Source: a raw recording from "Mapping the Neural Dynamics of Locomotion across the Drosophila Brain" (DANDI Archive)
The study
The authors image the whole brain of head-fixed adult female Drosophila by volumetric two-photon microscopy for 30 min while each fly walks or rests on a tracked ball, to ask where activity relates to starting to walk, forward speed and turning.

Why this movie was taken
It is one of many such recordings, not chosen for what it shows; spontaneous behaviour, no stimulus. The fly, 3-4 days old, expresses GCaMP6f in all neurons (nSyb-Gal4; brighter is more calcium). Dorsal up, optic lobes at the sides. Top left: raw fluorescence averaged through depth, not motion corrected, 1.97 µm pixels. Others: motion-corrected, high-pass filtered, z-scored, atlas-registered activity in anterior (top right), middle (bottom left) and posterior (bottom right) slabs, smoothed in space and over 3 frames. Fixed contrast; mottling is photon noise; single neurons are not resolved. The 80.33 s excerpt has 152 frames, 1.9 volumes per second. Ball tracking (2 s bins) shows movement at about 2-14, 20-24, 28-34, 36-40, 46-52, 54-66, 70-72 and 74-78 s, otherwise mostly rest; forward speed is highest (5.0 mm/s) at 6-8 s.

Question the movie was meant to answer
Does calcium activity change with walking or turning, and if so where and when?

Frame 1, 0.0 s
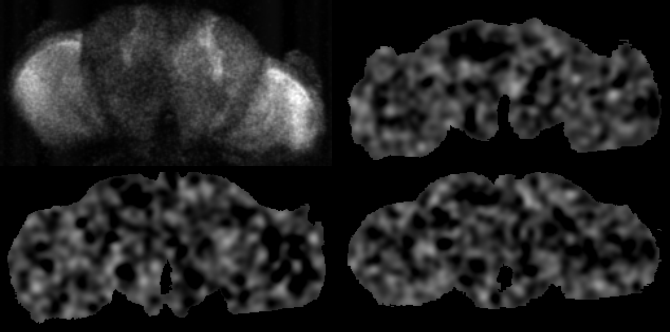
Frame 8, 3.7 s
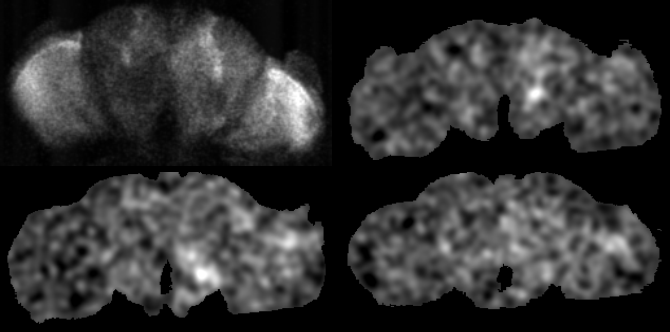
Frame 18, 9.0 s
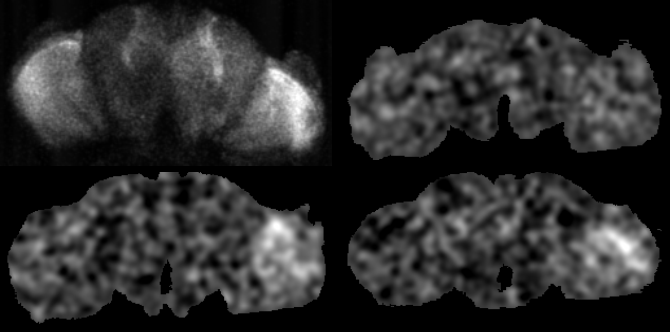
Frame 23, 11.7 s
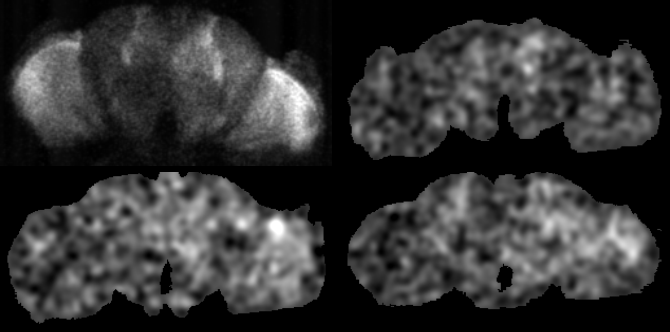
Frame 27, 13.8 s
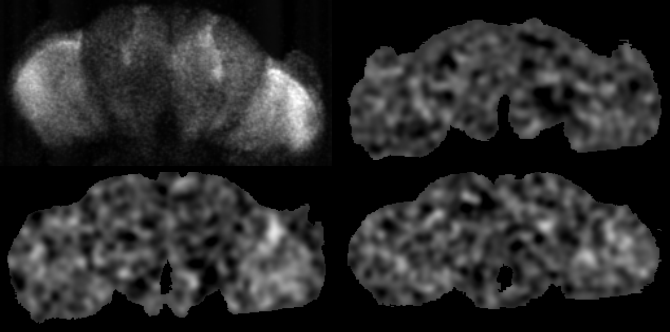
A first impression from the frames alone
One optic lobe follows walking strongly while its partner barely takes part. Seen: in every substantial bout the same lobe fills and empties (9.0, 22.9, 49.5-50.0, 55.9-61.7, 66.5 s), while the partner changes little and does not go the opposite way. The notes give raw changes of about 9% and 1%, whereas five other flies of the dataset show similar changes in both lobes. Both lobes are bright in raw fluorescence, so indicator is present in each. Known: walking raises activity and gain in fly visual neurons on both sides. Inference: asymmetric visual input, injury, a covered eye, or a local failure of neuromodulatory drive would fit better than turning, because the leading side never switches.

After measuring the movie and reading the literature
One optic lobe barely follows walking, one fly
In one walking fly, one visual lobe brightens about 12% with movement while the other, equally visible lobe brightens under 2%, whereas in five other flies the two lobes rise together; the cause is untested, and damage or disconnection of that lobe is only the likeliest guess.

What could not be tested comes first: the cause. No eye inspection, light stimulus, anatomy channel, signed turning or further minutes of this fly were available, and the source paper could not be opened.

What is seen is firm but is one fly of six. When fly_099 walks, its image-right optic lobe brightens by 12.15% while the image-left lobe brightens by 1.68% (95% intervals 10.0-14.5 and 0.9-2.6). The right lobe rose more than twice as much as the left in 8 of 8 bouts, against 6 of 45 in the five other flies, most of those with near-zero changes. The right lobe itself rose by more than 2% in only 6 of 8 bouts, so the first reader's "every substantial bout" holds for the larger ones. The other flies have left/right ratios of 0.76-1.0, two with a mild right bias.

The result survives removing registration, splitting the clip, changing region threshold or response time and shifting the movement trace. Depth averaging is unlikely to produce it because three separate slabs agree, nor atlas alignment, because the raw panel agrees. The excerpt is 80 s, so persistence is unknown.

The deficit is concentrated in the lobe. The effect falls across its border, while central halves are near but not equal (8.2 and 11.1%). Low signal is a poor account because raw percentage change is reduced and photon-noise slopes match.

The lobe is weak, not dead: its small walking effect exceeds chance, one patch follows walking, and a posterior patch flashes four times independently of the walking trace.

Partial injury or disconnection is the likeliest cause (about 50%), by inference. Against it stand the live patch, unremarkable resting fluorescence, and texture evidence that is weak because a similarly smooth lobe in fly_094 responds normally. One-sided visual input is the main rival (about 25%): the right lobe is high relative to its central brain (1.10 against 0.47-0.80 in controls), although its interval overlaps two of them. Against vision, global walking activity persists with painted eyes and in a norpA fly, but lobes were not quantified in the passages read. Optical artefact (about 15%) and loss of neuromodulation (about 8%) remain open; turning is unlikely because the side never switches.

The nearest opened paper, PMC10168698, reports walking-linked optic-lobe activity and turn-linked side differences. Left as new is a persistently near-unresponsive lobe in one fly, chiefly a warning to check symmetry per fly before averaging.

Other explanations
1. One-sided visual input (glue on or damage to one eye, uneven light), about 25%. For: glue is applied between the eyes; right lobe / right central ratio here is 1.10 (95% 0.85-1.36) against 0.47-0.80 in ten control lobes, though its interval overlaps that of 094 right (0.63-0.91) and 100 right (0.66-0.90); the left ratio 0.21 (0.11-0.32) is below all ten. Against: global walking activity persists with painted eyes and in one norpA fly, but the passages read do not quantify the optic lobes. Direct test not possible here.
2. Local loss of neuromodulatory drive in an otherwise intact lobe, about 8%. For: an excitable patch remains. Against: nothing separates it from injury.
3. Optical artefact (background, scatter, signal-to-noise), about 15%. For: lowest texture; left central brain dimmer (152 vs 257) and somewhat less modulated (8.2 vs 11.1%). Against: raw dF/F is reduced, not only z; photon-noise slopes 3.20 vs 3.39; a patch reaches z 0.22; about 86% of left light would need to be inert.
4. Turning side, about 2%. Against: side never switches and lobes do not oppose. Signed turning not supplied.

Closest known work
Nearest opened: PMC10168698 (keyword passages): walk-linked global activity with optic-lobe components, similar with painted eyes; side differences tied to turning. Same: walking-linked optic-lobe activity. Left as new: one lobe in one fly that is persistently near-unresponsive regardless of bout.
PMC6395010 (passages): global increase on walking, also in a norpA fly; turn maps antisymmetric in named central regions; says dissection may affect the fly's state and excitation light may drive optic-lobe patterns. No one-lobe loss in the passages read.
PMC10495430 (passages): most neurons track running; ensembles often bilaterally symmetric; no optic-lobe asymmetry in the passages read.
PMC3810598 (abstract only): octopamine and locomotion alter a visual motion neuron; bears on rival 2 only.

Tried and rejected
Drift or motion. Region threshold and response time constant. Chance. Signal-to-noise only. Whole-hemisphere weakness (halves nearly matched). Dead left lobe. Display clipping.
Projection and excerpting: the raw panel averages planes 7-42 of 49 and could dilute a responsive layer, but three separate z slabs agree; atlas registration could misplace the left lobe, but the raw panel is unregistered to the atlas and agrees. The excerpt was chosen for variable ball movement, so persistence over 30 min is unknown.
My first reading of the posterior patch used coordinates about 10 px off and missed it; corrected in a check. Its four peaks fall near bout onsets (chance 0.0036), but patch and window were chosen afterwards and onsets are known to 2 s: a lead only.

